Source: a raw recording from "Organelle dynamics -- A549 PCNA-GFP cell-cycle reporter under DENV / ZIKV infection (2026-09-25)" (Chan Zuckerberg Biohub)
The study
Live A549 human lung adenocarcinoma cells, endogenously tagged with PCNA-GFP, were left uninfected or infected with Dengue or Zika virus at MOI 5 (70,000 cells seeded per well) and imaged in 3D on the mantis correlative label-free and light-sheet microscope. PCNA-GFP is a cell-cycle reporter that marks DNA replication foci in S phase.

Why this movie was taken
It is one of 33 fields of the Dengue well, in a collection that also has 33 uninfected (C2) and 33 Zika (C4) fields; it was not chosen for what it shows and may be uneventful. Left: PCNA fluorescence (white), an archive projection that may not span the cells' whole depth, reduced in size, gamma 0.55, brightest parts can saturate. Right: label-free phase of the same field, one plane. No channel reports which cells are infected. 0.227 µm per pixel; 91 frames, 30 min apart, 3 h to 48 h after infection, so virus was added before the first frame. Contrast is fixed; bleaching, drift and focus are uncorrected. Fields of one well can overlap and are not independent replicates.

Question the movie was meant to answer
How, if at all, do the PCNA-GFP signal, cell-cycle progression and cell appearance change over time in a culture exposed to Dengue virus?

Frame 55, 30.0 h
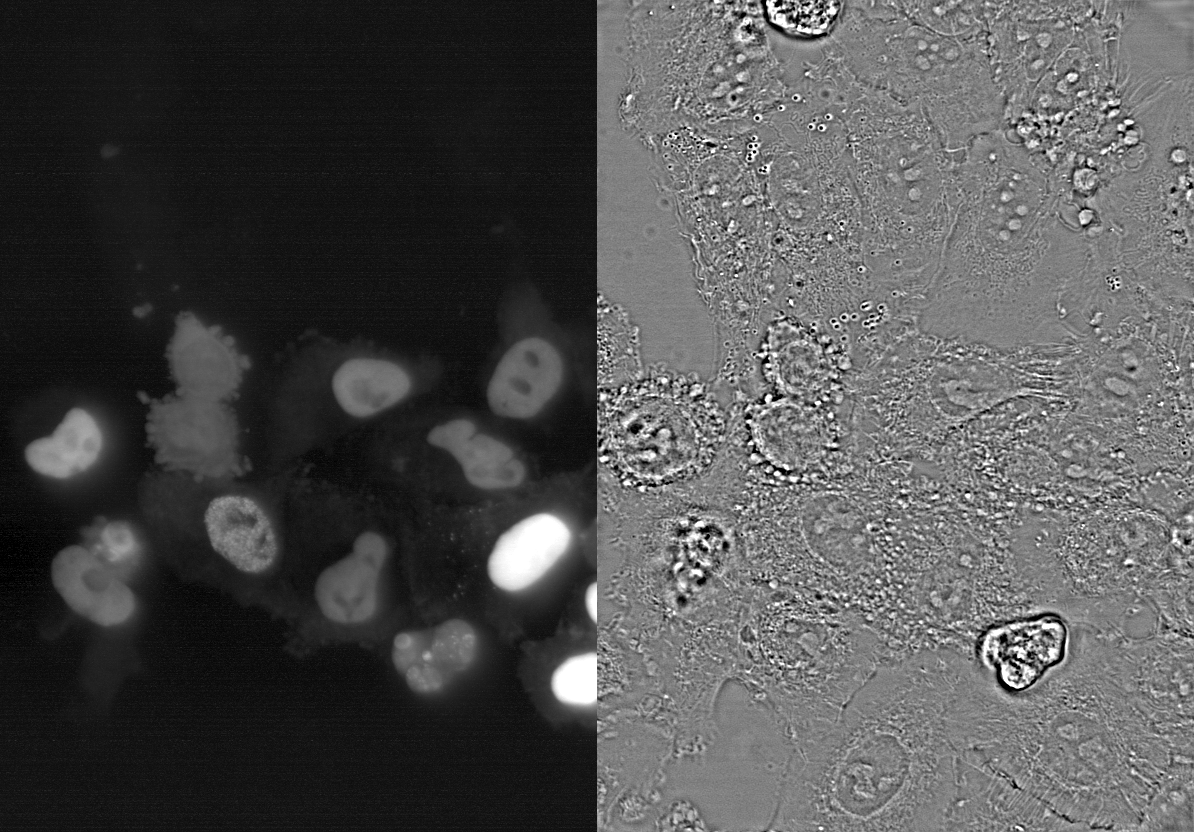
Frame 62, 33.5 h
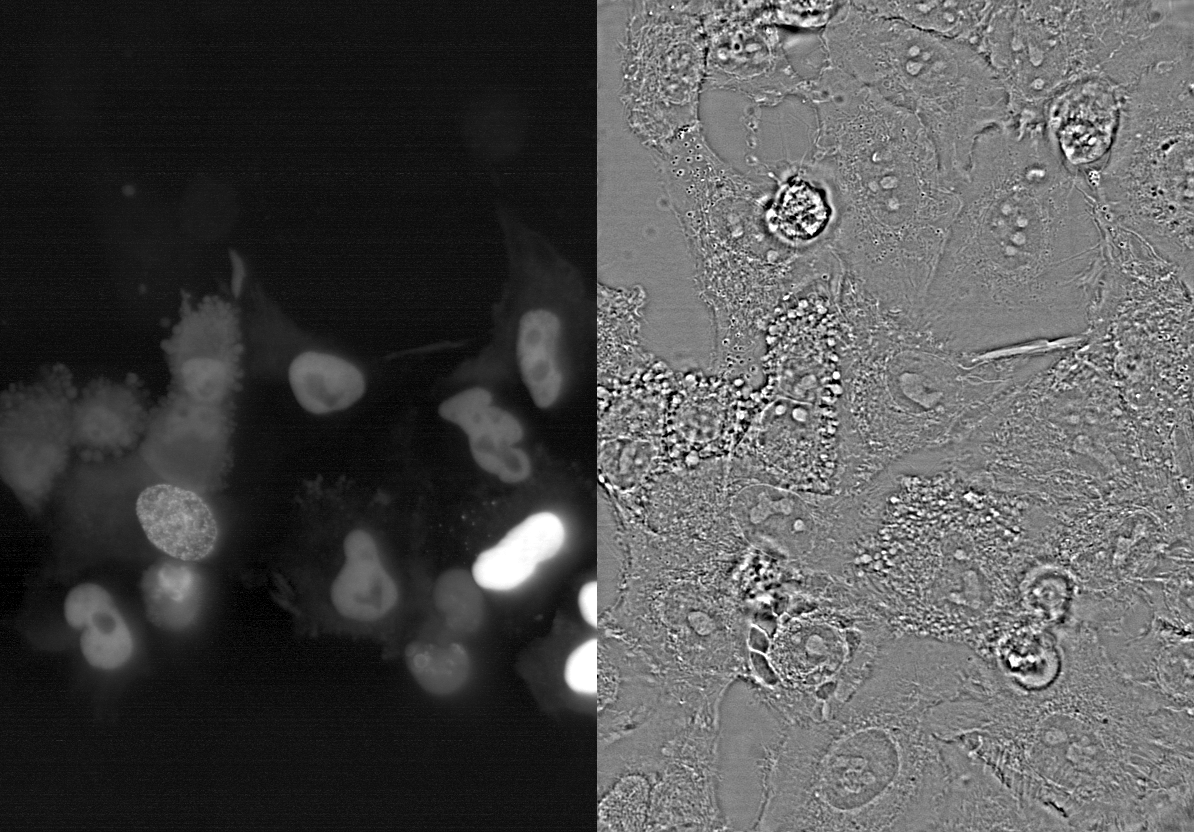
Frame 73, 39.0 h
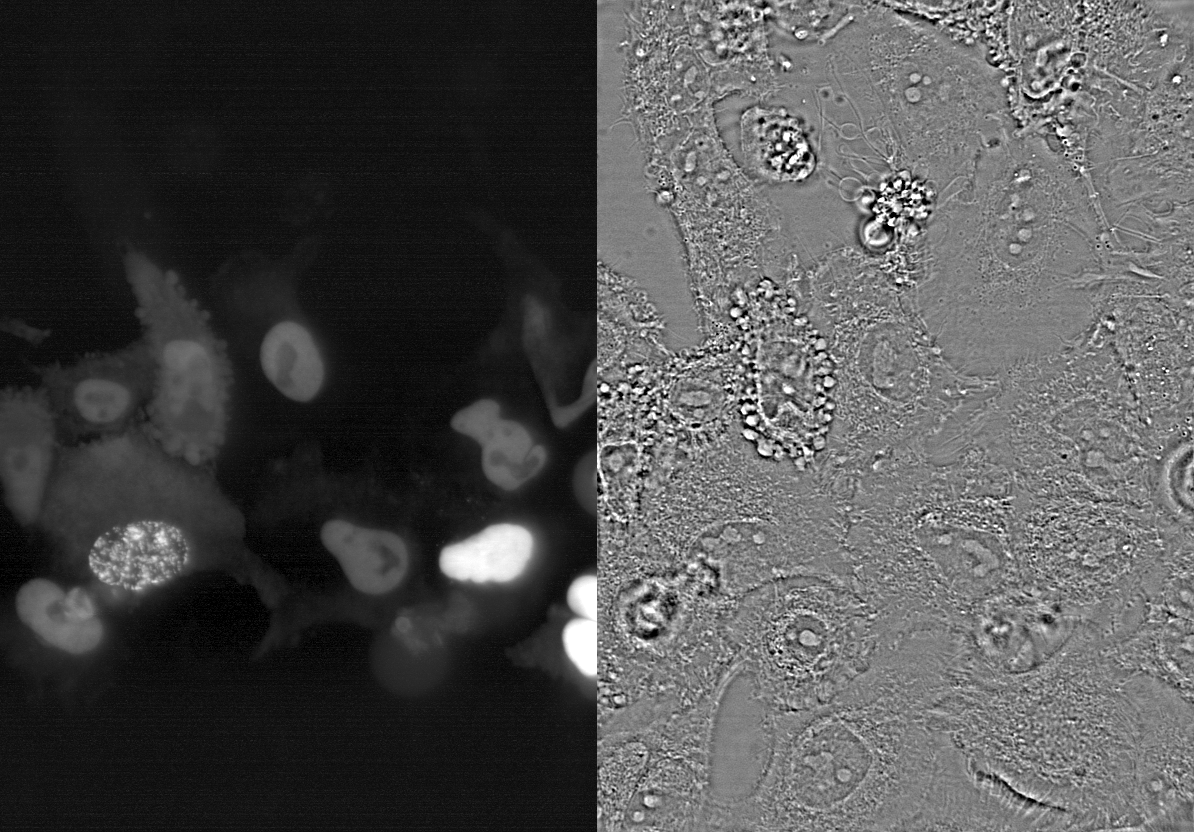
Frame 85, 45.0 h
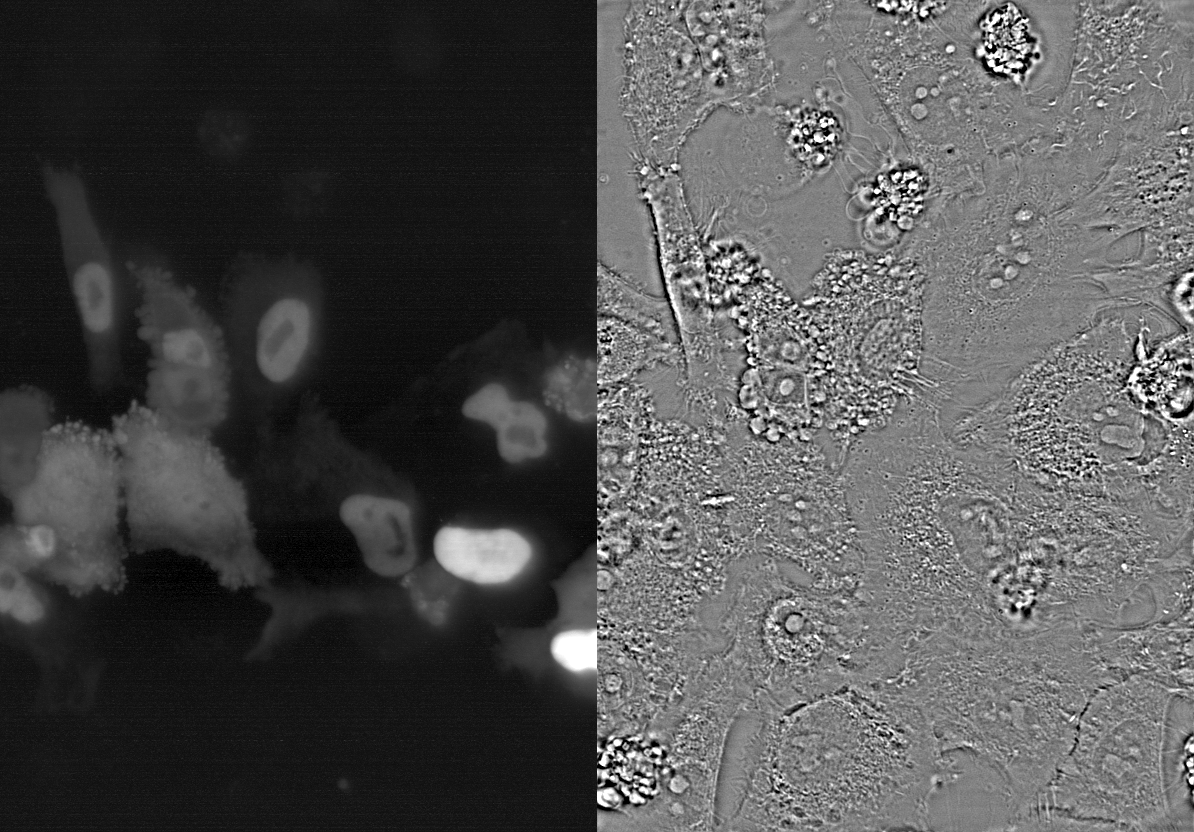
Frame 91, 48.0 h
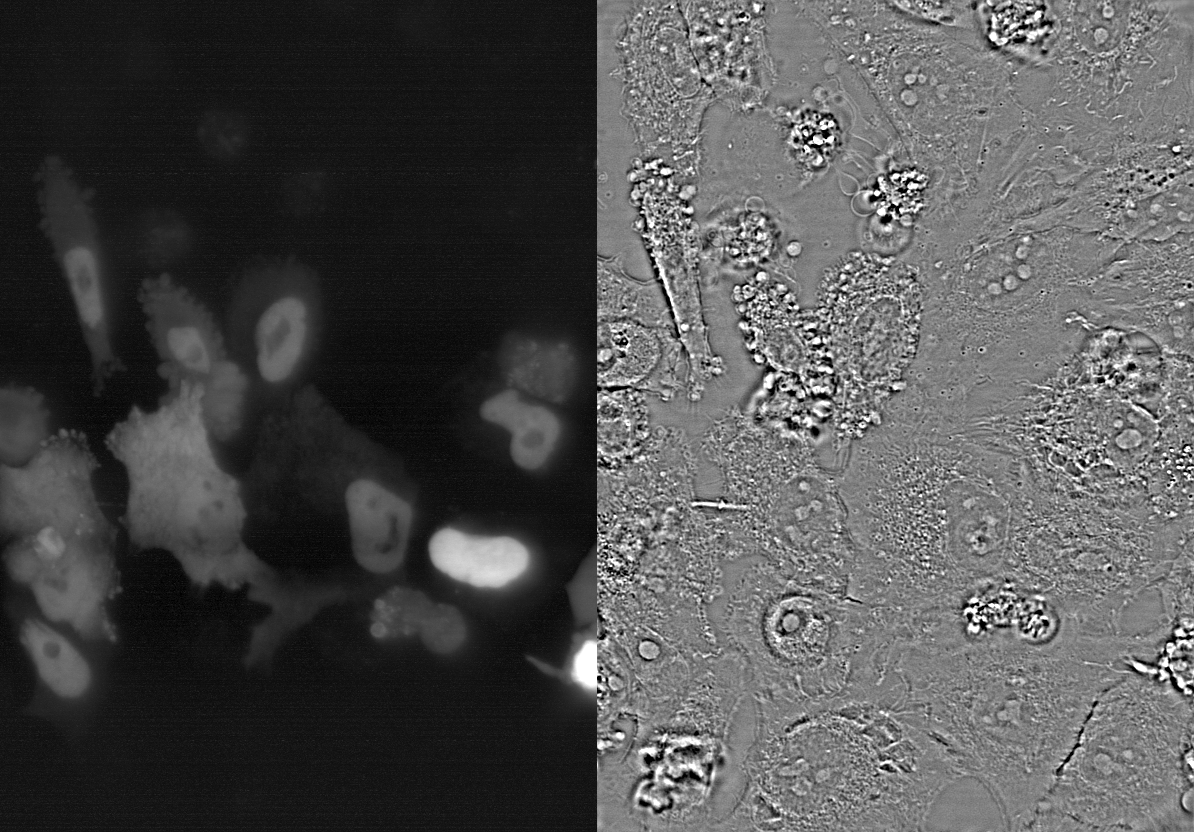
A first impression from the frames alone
Cytoplasmic PCNA rises before mitosis, while the nucleus is still intact. Seen: this cell's body is dim while its nucleus has dense early-S foci, but becomes clearly visible by about 36-39 h and bright at 40-42.5 h, with a defined nucleus throughout. Earlier S and G2 cells, including the lowest cell at 8-9.5 h and both first-division daughters at 26-28.5 h, have almost dark cytoplasm. Its own daughters then stay mostly cell-wide for four hours. Inference: weaker import, retention or barrier function may begin in the mother's interphase, so the late delay may not be purely post-mitotic. Established: Dengue infection can deplete nucleoporins. More tagged PCNA, a thicker cell or overlap could also explain the rise.

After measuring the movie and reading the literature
Replication protein fills one cell's body before division
In one cell of a Dengue-exposed culture, the tagged replication protein PCNA built up in the cell body over about seven hours before division while the nucleus still looked intact; 13 other dividing cells measured did not show this, but one uninfected cell that never divided did something similar.

PCNA is the clamp that holds DNA polymerase on replicating DNA, and in these cells it normally stays nuclear until the envelope breaks down. The claim kept here is narrow: one of 14 measured pre-mitotic cells, in a Dengue-exposed well, gained cytoplasmic PCNA hours before it divided. It was one of four in the Dengue field, against none of eight uninfected and none of two Zika cells.

Tests needed to name a cause could not be run. No channel marks infection, there is no import reporter or 3D stack, and the one other Dengue field opened was only viewed. Cause and mechanism are untested.

What is seen: the cell enters S phase at about 27.5 h, shows coarse late-S foci at 38.5-39.5 h, is smooth and G2-like from about 40 h and rounds up at 43.5 h. After undoing the display gamma its cytoplasm climbs from 33-46 units at 33.5-35.5 h to 106 at 42.5 h, and the patch ratio from about 0.15 to 0.33. The empty side of the same nucleus stays near background. Foci, nucleoli and nuclear edge remain clear.

What went against it: the rise is uneven, the ratio was already above 0.2 just after the cell's previous division, and a ring measure of brighter sectors does not rise from 33.5 h, probably because neighbours overlap it early. Three uninfected cells also had single high ring values beside neighbours.

Could the projection have made it? In part. The rounded mitotic cell reads about a third too low, so geometry changes totals. Geometry alone is less likely, because the cytoplasm more than tripled as the outline widened while the nucleus rose only 37%.

Total PCNA roughly doubles in a normal cycle; the oddity is where the new protein stayed. The nearest paper opened, PMC7354628, reports nucleoporin loss in Dengue infection at 24-48 h but no PCNA and no single-cell timing. A549 proteomics found no protein clearly falling in the nucleus while rising in the cytoplasm.

Two results weaken a viral reading. An uninfected nucleus that never divided shows a similar climb, from about 0.04 to 0.3 after 36 h, though with shadow stripes. And cell B had dark cytoplasm before dividing, yet one daughter stayed poorly nuclear for up to 19 h, so slow recovery does not require a leaky mother.

The observation is confirmed in one cell; the explanation cannot be told. A decisive test would score 3D nuclear and cytoplasmic PCNA in late S/G2 cells with a viral stain and an import reporter.

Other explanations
1. Dengue-weakened import, retention or barrier beginning in interphase: about 25%. For: timing (36-43 h) fits reported nucleoporin loss at 24-48 h; the target's nucleus is dimmer (about 315) than A and B (350-470) yet its cytoplasm is brighter, so plain overflow at high concentration does not fit. Against: infection unknown, an uninfected cell does something similar, 1 of 4 measured dividing cells in the Dengue field.
2. Thickness, spreading or projection: about 20%. The rounded mitotic cell reads 2.17M against about 3.47M just before and after, so geometry alone can change projected totals by over a third, and more of the cell body entering the projected depth could inflate the rise. Against it as sole cause: cytoplasm rose more than three-fold while the outline widened, and the nucleus in the same projection rose only 37%.
3. Neighbour overlap or nuclear glow: about 5%. Contaminates ring values at 58-66; later the rise fills the cell's own outline and its empty side is dark.
4. Early prophase permeability: about 5%. Can explain frame 81, not the rise during S-phase foci.
Against the reader's link to slow post-mitotic recovery: B had a dark cytoplasm before mitosis, yet one daughter's cytoplasm/nucleus ratio was about 0.41-0.63 from 2.5 to 19 h after division (1 daughter, hand-placed patches). Delay can occur without a leaky mother. The target's own daughters were viewed, not measured.

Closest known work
Nearest: PMC7354628, opened, passages read. Dengue and Zika alter or cleave nucleoporins through NS2B3; Nup153, Nup98 and Nup62 are reduced at 24 h in Dengue, Nup62 by imaging at 48 h. Same: virus and time window. Differs: cell populations, no PCNA, no cell-cycle timing. What is left as new: a timed pre-mitotic cytoplasmic rise of PCNA in a single cell, cause unknown.
- PMC3966871, opened, passages read: Dengue-2 infected A549 proteomics. NUP210 and KPNA2 decreased, but 'No proteins were found to significantly decrease in the nucleus whilst increasing in the cytoplasm'. Bulk, no time-lapse.
- PMC5464964, opened, passages read: endogenous mRuby-PCNA roughly doubles through the cycle and spreads to the cytoplasm after envelope breakdown; no pre-mitotic cytoplasmic rise in the passages read.
- PMC5069676, opened, passages read: CRM1-dependent cytoplasmic PCNA in drug-resistant leukaemia cells; a virus-free route, no cell-cycle timing.

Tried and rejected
- Nuclear halo: rejected by the cell-free side.
- Field-wide background change: rejected, background stable.
- Saturation: at most 0.9% of nuclear pixels, frame 74 only.
- Contraction: not supported, outline grew.
- 'All G2 cells do this': rejected, 0 of 13 comparators.
- Projection depth: NOT rejected as a contributor (frame 82 total).
- Ring c80/N as proof of a rise: does not show one from frame 62, so not used for that.
- Automated survey of all nuclei printed nothing, reason unknown; not used.
- A check output was cut off in the Zika bright cell; the last track (0168 bottom cell) gave no values.
- Target masks merged with debris at 60-61 and lost pixels at 52 and 74; uninfected 0168 masks failed at 79 and 91.

